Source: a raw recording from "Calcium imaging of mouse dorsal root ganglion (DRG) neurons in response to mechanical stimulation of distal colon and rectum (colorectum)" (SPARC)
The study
Colorectum, spinal nerves and ipsilateral T12 to S1 DRGs were removed together and kept in 32–34°C Krebs solution. The colorectum was distended, sheared and then perfused with chemicals while single ganglia were filmed, to characterize the sensitivity of colorectal afferents and map where their cell bodies lie.

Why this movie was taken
It is one of many recordings, not chosen for its content. It shows the L1 DRG of a female, 16 weeks old, zymosan group (treatment not detailed). The stimulus, read from the file name, is fluid flow along the colorectal lining (20–30 ml/min in the record); onset times are not recorded. "Lyr2" may mean a second focal layer; this is unsure. VGLUT2 sensory neurons express GCaMP6f (brighter when calcium rises); only a small share of a ganglion's neurons serve the colon. Top: widefield fluorescence, reduced. Bottom: the same field aligned, each spot's rise over baseline relative to its surroundings (black none, white 4%), lightly smoothed. It hides field-wide changes; focus shifts, movement, debris or dust can light it up. 175 frames, 0–34.8 s, one kept in 12, so brief events may be missed. Scale not recorded; the record's pixel size and frame rate do not fit this file.

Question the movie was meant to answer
Do any neurons in this ganglion change their calcium signal during mucosal shear, and if so which, when and for how long?

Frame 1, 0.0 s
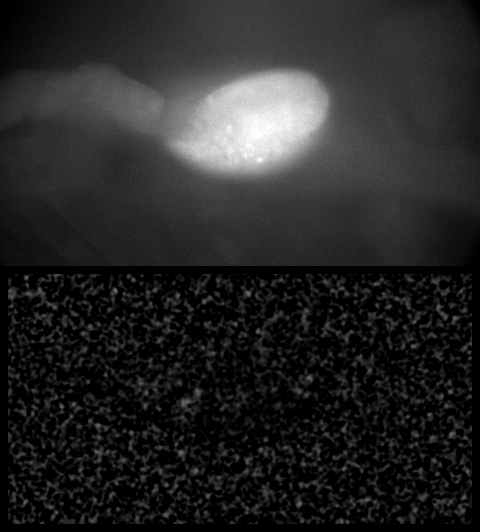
The L1 ganglion holds the cell bodies of sensory neurons whose single axon splits, one branch running out to the periphery and the other into the spinal cord. Only a few of these neurons are likely to supply the colorectum. When flow drags on the colon lining, their endings, if shear-sensitive, should open mechanically gated channels, depolarize and fire. Spikes that invade the cell body open voltage-gated calcium channels there, and GCaMP6f in VGLUT2 neurons reports the calcium entry, typically rising within a fraction of a second and fading more slowly. The test is whether any cell body here does this during shear.

For now the ganglion appears quiet. Its packed, GCaMP-expressing neurons make it far brighter than the neighbouring pale trunk, probably spinal nerve or root, and a few cell-sized bright spots stand out toward one edge. That brightness may reflect more indicator, higher resting calcium or better focus, so it is not evidence of firing. The rise-over-baseline map is almost all noise, and none of those bright spots lights up in it. One faint, diffuse patch lies at the ganglion's tapered end, facing the trunk; it is too weak and ill-defined to call a neuron, and slight movement or focus change at that edge could produce it. Whether flow has begun is unknown.

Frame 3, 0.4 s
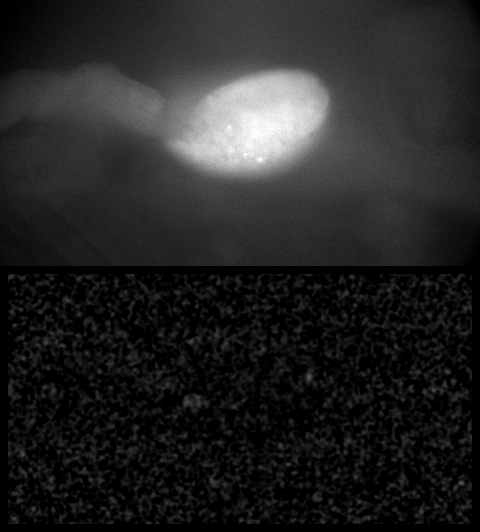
No neuron clearly begins a calcium response over this interval, but one cell may already hold raised calcium. Two places in the ganglion stay slightly above baseline without visibly climbing, so neither shows the rise expected when a burst of spikes first reaches a cell body.

The compact point nearer the rounded end, already present at the start, is about the size of one neuron and stands above the ganglion's ordinary noise at roughly 1%. It lies inside the tissue, where a small slip would change little, so it is probably a cell with calcium lingering from earlier spontaneous firing. A brighter baseline chosen from a quieter moment would make it look this way from the first frame.

The patch at the tapered end is broader and sits on the ganglion's edge, away from the brightest cell bodies. Slight drift of that edge explains it better than a firing cell. The brightest cell bodies remain unchanged, and nothing here can be tied to shear. A later fall or sharp rise of the compact point would be more informative.

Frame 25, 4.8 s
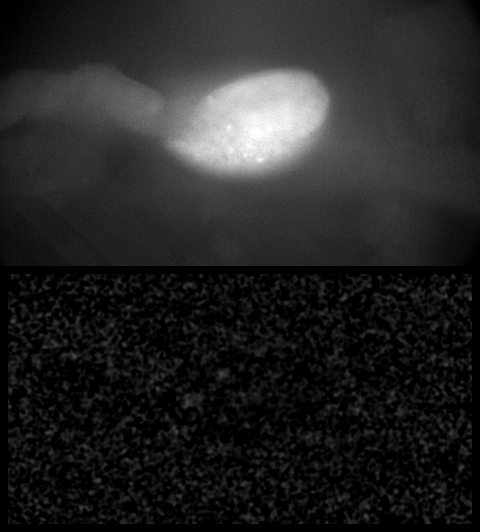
One neuron near the rounded end is probably clearing calcium and briefly refilling, which looks like resting activity. Its compact point fades by about 1.6 s, returns more weakly near 3 s and is gone by about 4 s. Extrusion after spikes, a second small bout and extrusion again would give this course, and the signal, about 1%, is larger than chance produces elsewhere in the ganglion. The tissue hardly moves meanwhile, so a slip does not explain it. No cell yet shows a strong, sharp rise, so there is no sign of a shear response, whether or not flow has begun.

The broader patch at the tapered end persists at a low, slightly weaker level, wavering without a new rise. A spike burst should instead rise and decay, so slow drift of the tissue edge is likelier.

A second compact point now appears near the ganglion's upper margin, toward the tapered half, reaching about 1% at 4.8 s. It lies where brightness is nearly even, so movement would barely affect it. It is a plausible small calcium rise in another cell, but needs to recur before it counts as one.

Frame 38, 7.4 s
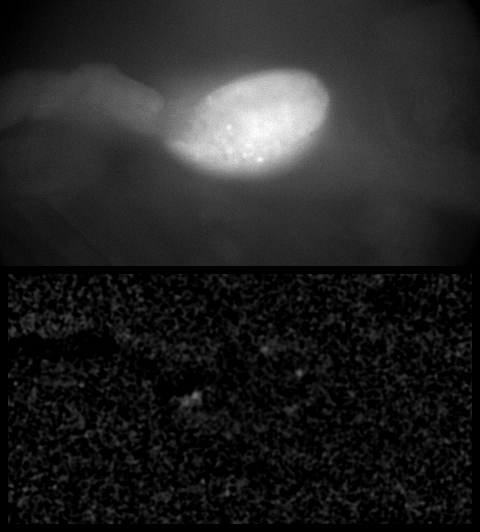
One neuron in the rounded half begins to take up calcium. A compact point deep inside the tissue climbs from about 6.8 s and reaches roughly 2% by 7.4 s, about twice the largest excursion of quiet tissue nearby. It lies just beside, not on, the point seen at the start, so it is probably a neighbouring cell. Spikes reaching this cell body would load it in such steps. The ganglion was nudged slightly, by about 0.2% of its length, near 6.4 s; flow starting could do that, but the movie does not report flow.

A fainter point near the upper margin appears at about 6.2 s and again by 7.4 s. It could be a second weakly active or deeper cell. The earlier upper-margin spot toward the tapered half has faded.

At 7.4 s the whole field also starts to dim, tissue and empty surroundings alike, while the ganglion stays in place. The dark band along the trunk and the dark zone beside the tapered end belong to this change in lighting, so they say nothing about axons or cells. The tapered-end patch had strengthened at 7.0 s, before the dimming, and slight edge movement suits it better than calcium.

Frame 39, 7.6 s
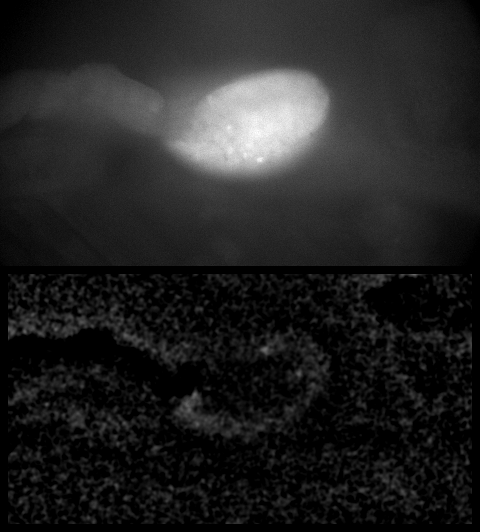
The neuron in the rounded half keeps raised calcium, while a drop in lighting sweeps over the whole field. Between 7.2 and 7.6 s the empty surroundings lose about 13% of their light, the trunk 10% and the ganglion only 5%, and the tissue does not move measurably. Calcium cannot fall together in ganglion, nerve and empty bath, so this is a loss of stray or excitation light. Because bright tissue loses the smallest fraction, the ganglion's margin seems to gain relative to its surroundings and a rim appears; the trunk loses more and seems to darken. Neither rim nor band reports firing.

The neuron's point weakens from about 2% to 1.5% but stays compact and in place, so some calcium may be clearing after a short first bout. The point near the upper margin also remains distinct, at roughly its earlier strength or slightly above. Both are candidate neurons, though the upper one lies close to the false rim and is less secure. The tapered-end patch has merged into that rim and cannot be read.

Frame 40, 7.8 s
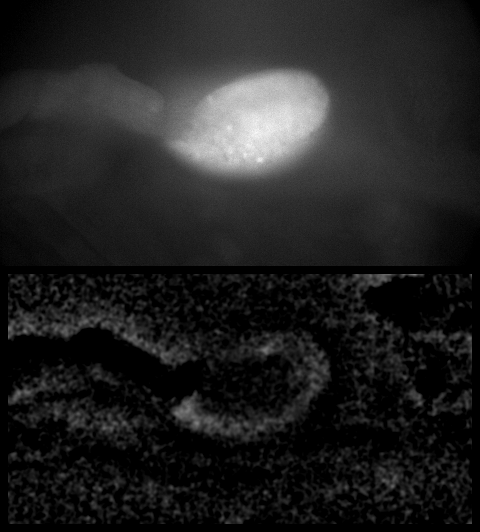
The neuron in the rounded half still holds a little extra calcium, about 1%, but the dimming makes it hard to see by eye. The field keeps losing light: by 7.8 s the ganglion is down about 8%, the trunk 16% and the empty surroundings 22%, with no measurable displacement. The rim along the lower and rounded margins and the fringes beside the trunk strengthen in step with this loss, as a pure change in lighting would make them.

In DRGs generally, cell bodies crowd the outer shell around a core of axons, so a rim could in principle mean many neurons firing together. But no part of the ganglion actually brightens, and the fringes lie where no cell bodies are expected, so mass firing is not what this shows.

The point near the upper margin still stands out at about 1.5%, now overlapped by the rim. It could be a small calcium rise, yet its position at the edge of the false rim keeps it tentative. A modest response elsewhere along the margin could be hidden for the moment.

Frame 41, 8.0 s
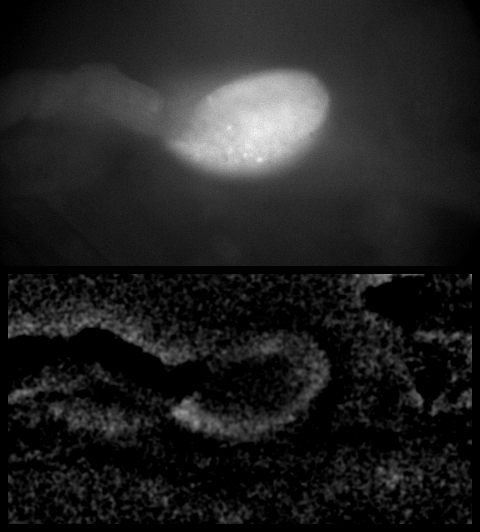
The dimming has reached its floor, and the neuron in the rounded half keeps a low calcium signal of about 1.3% beneath it. At 8.0 s the ganglion is down about 10%, the trunk 20% and the empty surroundings 28%. The rim and fringes keep their shape and gain only a little strength, following the light rather than the tissue, which has not moved. They therefore carry no information about axons or cell bodies.

The neuron has neither cleared fully nor climbed again since its first small rise, as if a few spikes had been followed by slow extrusion. The rest of the ganglion's interior stays dark in the map, and the brightest cell bodies show no rise of their own. They remain as distinct as before, even slightly crisper because less haze overlies them, so focus has not been lost.

The point near the upper margin has dissolved into the rim. Its calcium may have fallen, or the rim may simply be covering it, so this frame cannot decide whether it is a neuron.

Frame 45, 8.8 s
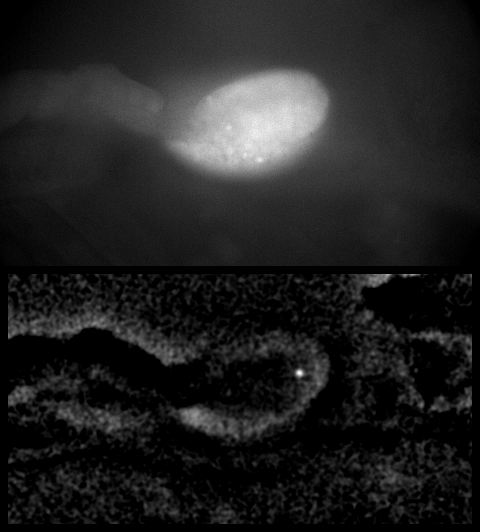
The neuron in the rounded half now takes up calcium strongly, the first convincing response in this ganglion. Its compact, cell-sized point, just inside the rim at the rounded end, had risen to about 2% by 7.4 s and sagged to about 1.4% by 8.2 s; it now climbs to 2.1% at 8.4 s, 3.5% at 8.6 s and 4.0% at 8.8 s. The lighting is steady over these frames and the tissue barely moves, so neither explains the rise. The stepwise climb in one place suits calcium accumulating through voltage-gated channels during a train of spikes. The percentage is probably diluted by light from the crowded cells around it.

Because the cell's first rise came before the field dimmed, the dimming did not set it off. The slight nudge of the ganglion near 6.4 s came just before that first rise. If flow caused the nudge, this could be a colonic afferent responding, but spontaneous firing or a tug on its axon could also explain it. No other cell body clearly joins in, and this one has not yet visibly peaked.

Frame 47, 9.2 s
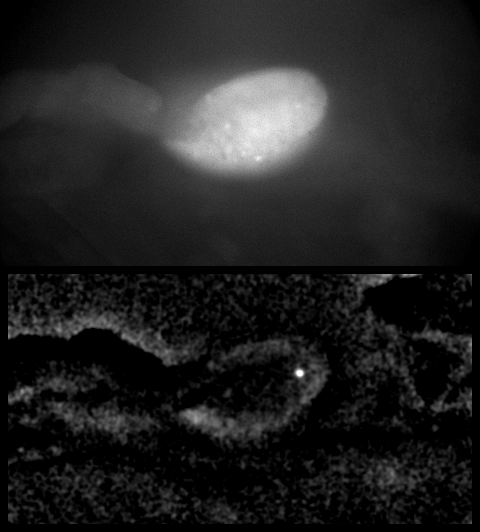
The same neuron near the rounded end is still accumulating calcium, which strengthens the case that it is firing repeatedly. Its fluorescence grows from about 4.0% above baseline at 8.8 s to 4.9% at 9.0 s and 6.2% at 9.2 s. The map is saturated by then, but the cell can be picked out in the fluorescence itself. About 0.8 s of steep climbing, after the smaller first rise near 7 s, suggests calcium entry is outpacing clearance, though slow indicator kinetics could prolong the rise after a short burst.

The ganglion is jolted sideways at 9.2 s by about 1% of its length, its first clear movement, yet the point stays fixed relative to the tissue, so it is not dust on the optics; debris on the ganglion is less easily excluded. The climb began before this jolt, so the jolt did not start it. Faint specks that appear elsewhere in the ganglion at the same moment are likelier to be imperfect alignment than second responses. Shear remains a possible, unproven trigger.

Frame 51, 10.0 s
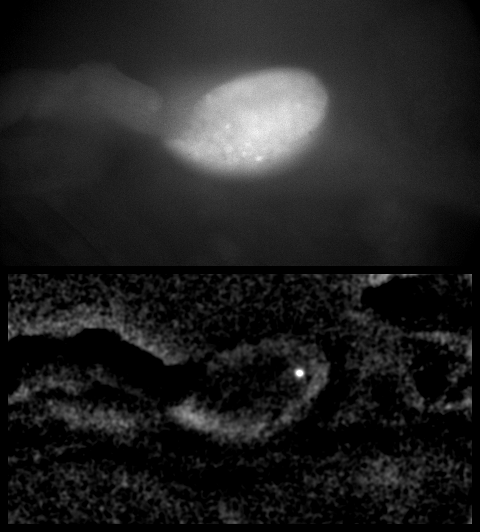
The neuron near the rounded end is holding its calcium high. Measured in the fluorescence, where the map's ceiling does not apply, it stays at about 6 to 6.7% above baseline from 9.2 to 10.0 s without spreading to neighbours. It has therefore levelled off after the climb, about 3 s after its first small rise. Continued spiking, with entry matching clearance, would sustain this; so would slow removal of calcium from a large cell body after a shorter burst.

The tissue slips again by 10.0 s, by a little under 1% of the ganglion's length, and the tapered-end patch stretches outward as it does. Some movement is expected if flow or gut contraction tugs on the attached nerves, but the movie does not show the colon. The rim persists because the field is still dim, and the bright cell bodies near the lower margin look crisper for the same reason, with less stray light over them; none gains a distinct signal. The single neuron's steadiness through movement and dimming favours real activity, though a link to shear is still unproven.

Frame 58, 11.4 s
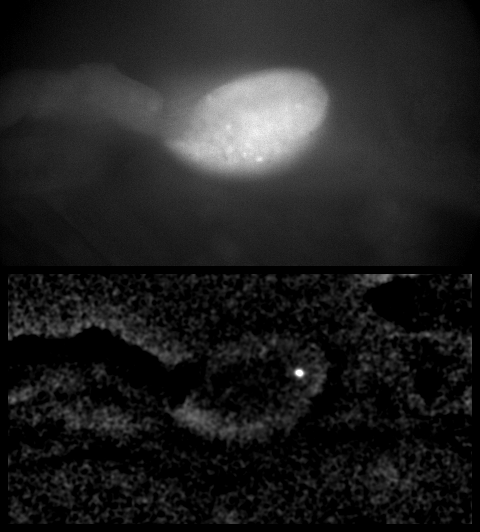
The neuron near the rounded end still holds high calcium, about 4 s after its first small rise, while the ganglion is pulled furthest from its starting place and then eases back. The tissue is displaced by about 1.2% of the ganglion's length at 10.6 s and has returned most of the way by 11.2 s. The neuron's signal stays near 6% throughout, compact and fixed relative to the tissue. If displacement had merely brought a bright cell or particle into view, it should have varied with these excursions.

The rim and trunk fringes weaken by 11.4 s because light begins to return to the whole field, so their fading says nothing about cells.

A plateau this long suggests continued firing. After a half-second train in other DRG neurons with the slower GCaMP6s, calcium signals decayed with a time constant of about 2.6 s, and trains of more than 50 spikes could leave a plateau [PMC6709205], so slow clearance remains possible. No second neuron clearly joins in. A slowly adapting afferent under steady flow would behave this way, but without a known onset, ongoing spontaneous firing fits equally well.

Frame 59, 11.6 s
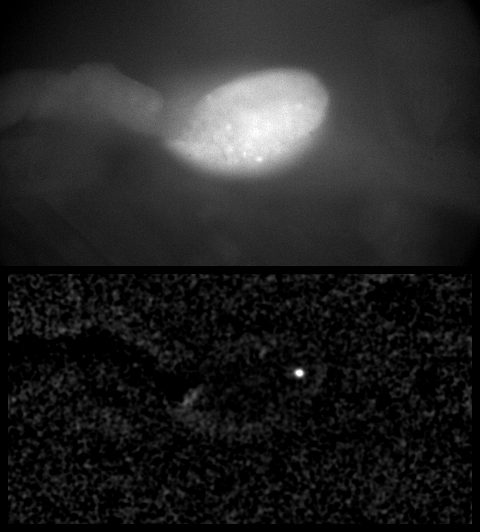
The neuron near the rounded end keeps its high calcium while the lighting snaps back, which is good evidence that its signal is real activity. Within 0.2 s the empty surroundings recover from about 74% to 95% of their first brightness and the ganglion from 90% to 97%. The false rim, the trunk fringes and the dark band nearly vanish with this, yet the cell stays compact, in place and about 6% above baseline. An artefact of the dimming should have gone with them; a particle that settled on the ganglion is still possible.

The ganglion does not move during this change. It remains displaced by about half a per cent of its length from where it began, so the thin streak left along the edge at the tapered end fits a small residual shift.

The cell was already rising before the light fell and remains high as it returns, so the lighting neither started nor sustained its activity. If a tug on its axon started the firing, calcium is outlasting the largest jolts. Continued flow, ongoing spontaneous spiking or slow clearance could each sustain it. No other neuron clearly emerges as the rim clears.

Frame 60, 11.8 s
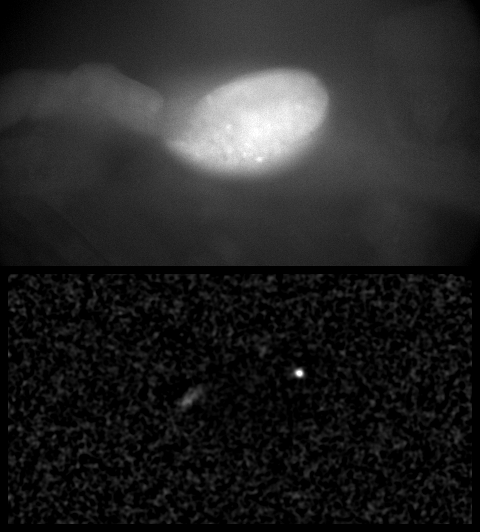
The neuron near the rounded end still holds high calcium, about 6% above baseline and roughly 5 s after its first small rise, although the lighting is now back to about 99% of its starting level. By 11.8 s the trunk's dark band, its fringes and the ganglion's false rim have sunk into the noise. The bright cell bodies near the lower margin look softer again because stray light once more lies over them, not because they have left focus. This cell has outlasted both the dimming and the largest jolts, so neither explains it. Its calcium has not measurably begun to clear.

The streak at the tapered end stays, slightly more distinct as its surroundings clear. It is elongated along the tissue edge, and the ganglion has settled slightly away from its first position, so residual misalignment there is likelier than a firing neuron. With the rim gone, no strong second response is revealed, only a very faint point near the upper margin. Clear activity remains confined to one cell, its trigger unknown.

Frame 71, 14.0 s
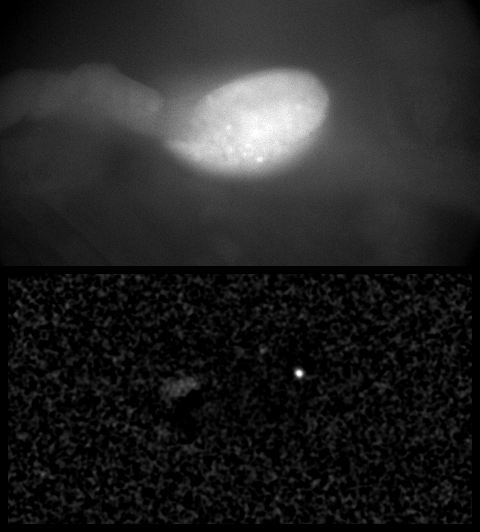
The neuron near the rounded end still holds high calcium, about 7 s after its first small rise. Its signal stays between about 5.5 and 6.5% through 14.0 s, compact and fixed in the tissue. Such a plateau makes a single brief spike burst less likely and ongoing firing more likely, though slow clearance, or a particle lodged on the tissue, would also look steady.

A second, weaker cell probably gains calcium near the upper margin. Its compact point grows from about 12.2 s, is strongest at 12.4 to 13.0 s, at about 1.3%, then weakens by 13.6 s and is returning at 14.0 s. It lies where the point of 6.2 to 7.8 s stood, and it exceeds anything chance produces at random sites in the ganglion. The lighting is now steady, so the earlier doubt about the false rim does not apply. Being so dim, it may lie out of focus.

The streak at the tapered end fades by 13.2 s. A broader patch then forms slightly farther out, toward the trunk, paired by 14.0 s with a dark zone on its ganglion side. A neuron taking up calcium would not darken its neighbour, so the edge is moving slightly.

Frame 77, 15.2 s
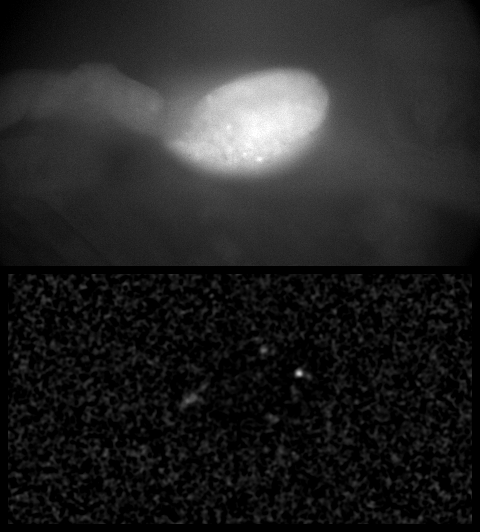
The neuron near the rounded end is clearing some of its calcium. From 14.2 s its signal falls from about 6% to about 4% above baseline by 15.2 s, the first real drop since it climbed. Slower firing would let pumps and exchangers outpace entry. Neither the lighting nor the sharpness of the tissue changes enough to account for it.

A faint compact point appears just beside it by 15.0 s, at the place that was bright in the first second of the movie. It is more likely that neighbouring cell refilling with calcium than light displaced from the bright neuron, though the two are close enough to blend.

The point near the upper margin is clearer too, at about 1.3 to 1.5% at 15.0 s, and in the same place as before. Its recurrence makes a weakly active neuron there plausible.

The ganglion is pushed slightly at about 14.6 s, by less than 0.5% of its length, and eases back. The tapered end follows, its patch and dark zone fading and the edge streak returning, so that signal is motion rather than calcium entry.

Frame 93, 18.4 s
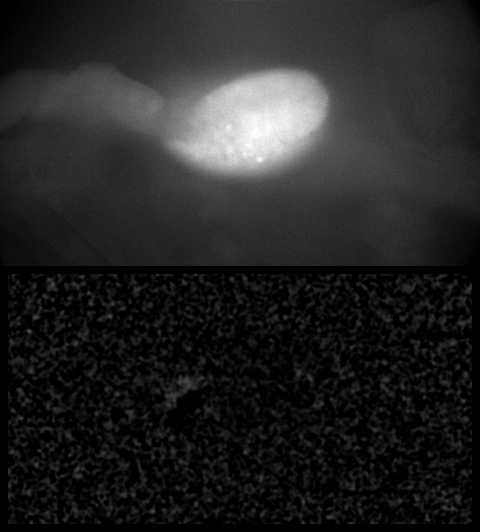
The neuron near the rounded end fires up once more and then clears its calcium. From about 4% at 15.2 to 15.8 s its signal climbs back to about 5% at 16.2 s, then falls to 2.6% at 17.4 s, about 1.5% at 18 s and is almost lost in the map by 18.4 s. Renewed entry followed by extrusion once firing stopped or slowed would give this course. Fading in place makes a lodged particle unlikely. Counting from its first rise near 7 s, the response lasted about 11 s.

Its neighbour, one to two cell-widths away, holds about 1 to 1.7% from 16 to 18.8 s, when the first cell is dark, so it is a separate source. Brief compact points also flicker at the tapered-half site of 4.8 s, near 17.6 s, and near the lower margin at 16.6 and 17.4 s; each is about 1 to 1.5%. The upper-margin point is gone by 16.8 s.

The ganglion now rocks, with pushes at about 14.6, 17.0 and 18.8 s, and the tapered end's patch and dark zone swing with it. The first cell's decline does not follow that rocking. The pushes might be the flow or gut contraction, neither of which is visible.

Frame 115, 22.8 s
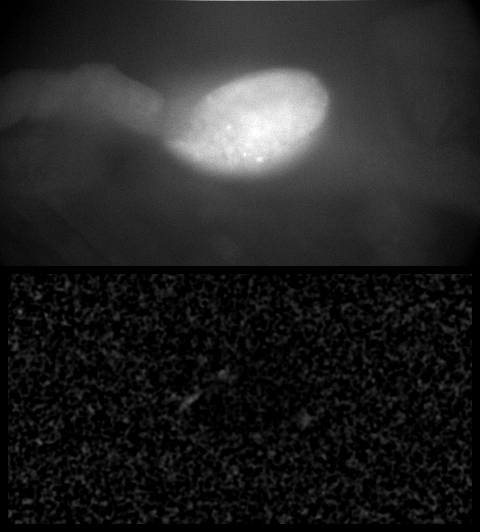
The neuron near the rounded end fires a second, smaller bout. After nearly vanishing at 18.4 s, its signal returns by 19.0 s at about 2.4%, builds to about 3.4% at 20.6 s and falls to about 1.3% by 21.4 s, gone by 23 s. Renewed calcium entry followed by clearance fits this rise and fall. The peak is about half the first plateau, which suggests fewer spikes.

The ganglion is now rocking regularly, with pushes at about 18.8, 20.4 and 22.2 s, each under half a per cent of its length. The tapered-end patch and dark zone come and go with them. The neuron does not: it stays bright across a full cycle and is dark through another, so movement does not produce its signal. So regular a beat may be pulses of flow or gut contraction, but the movie shows neither.

By 22.8 s a compact point lights again near the upper margin toward the tapered half, at about 1.3%, exactly where one stood at 4.8 s. It is probably a second neuron firing briefly. The faint patch in the rounded half near the lower margin is broader and sits near the steep tissue edge, so movement could make it. Repeated bouts could mean spontaneous bursting, or flow repeatedly exciting one afferent.

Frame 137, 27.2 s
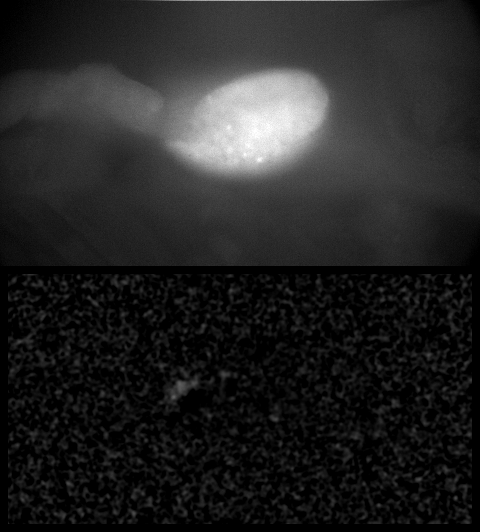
A second neuron, near the upper margin toward the tapered half, now fires clearly. Its compact point fades by about 23.6 s, then returns at 26.6 s, peaks at about 2% at 26.8 s and is nearly gone by 27.2 s. It has now lit at one place at 4.8, 17.6, 23.0 and 26.8 s, in even tissue where slight movement would change little. Short, isolated bouts suit a cell firing a few spikes at a time, and the first came well before the ganglion began to rock, so it does not need that disturbance to fire.

The first neuron, near the rounded end, gives a third, brief bout: about 2.2% at 24.2 to 24.4 s, fading by 25.0 s.

A broader patch near the lower margin of the rounded half is visible from about 22.8 to 25.8 s, strongest at 25.0 s at about 1%. It lies on the ganglion's steep outer edge, where a tiny shift makes a false signal of that size, so it is a weak candidate.

The ganglion keeps rocking about every 1.8 s, at 24.0 and 25.8 s, and the tapered-end patch follows. The cells' bouts differ in timing from it and from each other, giving no sign of one shared onset.

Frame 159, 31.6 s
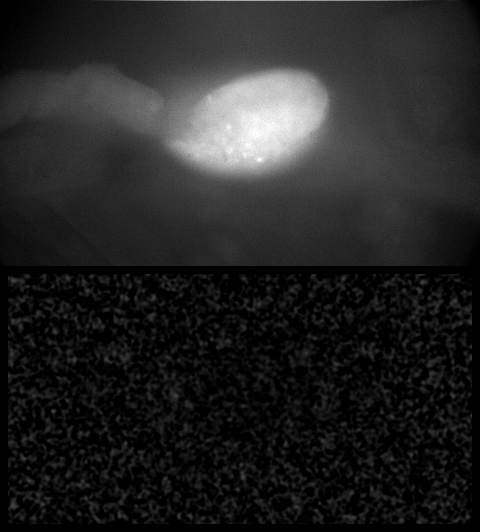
A neuron near the lower margin, close to the brightest cell bodies, fires briefly as the ganglion's rocking stops. Its compact point rises from 27.2 s, reaches about 2.5% at 27.6 s and is nearly gone by 28.2 s, with weaker flickers at 29.4 and 30.4 s. It lies well inside the edge and several cell-widths from the broad patch of 25.0 s, so it is a different site; it also flickered at 16.6 and 17.4 s. One peak coincides with a push of the tissue, but an equal push at 24.0 s lit nothing there, so a small calcium rise is likelier than movement.

The first neuron's site stays dark after its bout at 24.2 s. Its ending may have stopped being excited, adapted, or simply paused between spontaneous bouts.

The last push comes at 27.6 s, and from then the tissue lies almost still; the tapered-end patch and its dark zone fade by 28.0 s. The steady beat and abrupt stop suggest that pulsed flow was driving the rocking and has now ended, though gut contraction is not excluded. The first neuron had fallen quiet about 3 s earlier, while two other cells fired near the end, so firing does not simply follow this movement.

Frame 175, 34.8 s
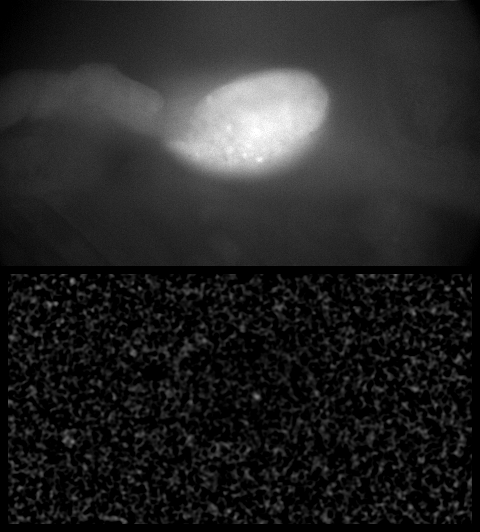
A neuron deep in the ganglion's middle starts to take up calcium as the movie ends, away from the other active sites. A faint rise from about 33 s becomes a compact point at 34.2 s and grows to about 1.2% by 34.8 s, well above anything random ganglion sites show in those last frames. Noise rises across the very last frame, but the point is already growing in the frames before it. That is probably early calcium entry, cut off before its size or duration can be judged.

The tapered-end patch returns weakly at 32.6 and 33.2 s and fades by 34.2 s, yet the ganglion itself hardly moves and the regular rocking does not resume. This rise therefore comes about 5 s or more after the rocking stopped, which favours spontaneous firing, although a late after-effect of the stimulus cannot be excluded.

The first neuron stays silent, about ten seconds after its third bout. It remains the best-supported responder, active for about 11 s and then in two shorter bouts; the other cells fired only small, brief bouts. Without flow timing, shear-driven and spontaneous firing cannot be separated.

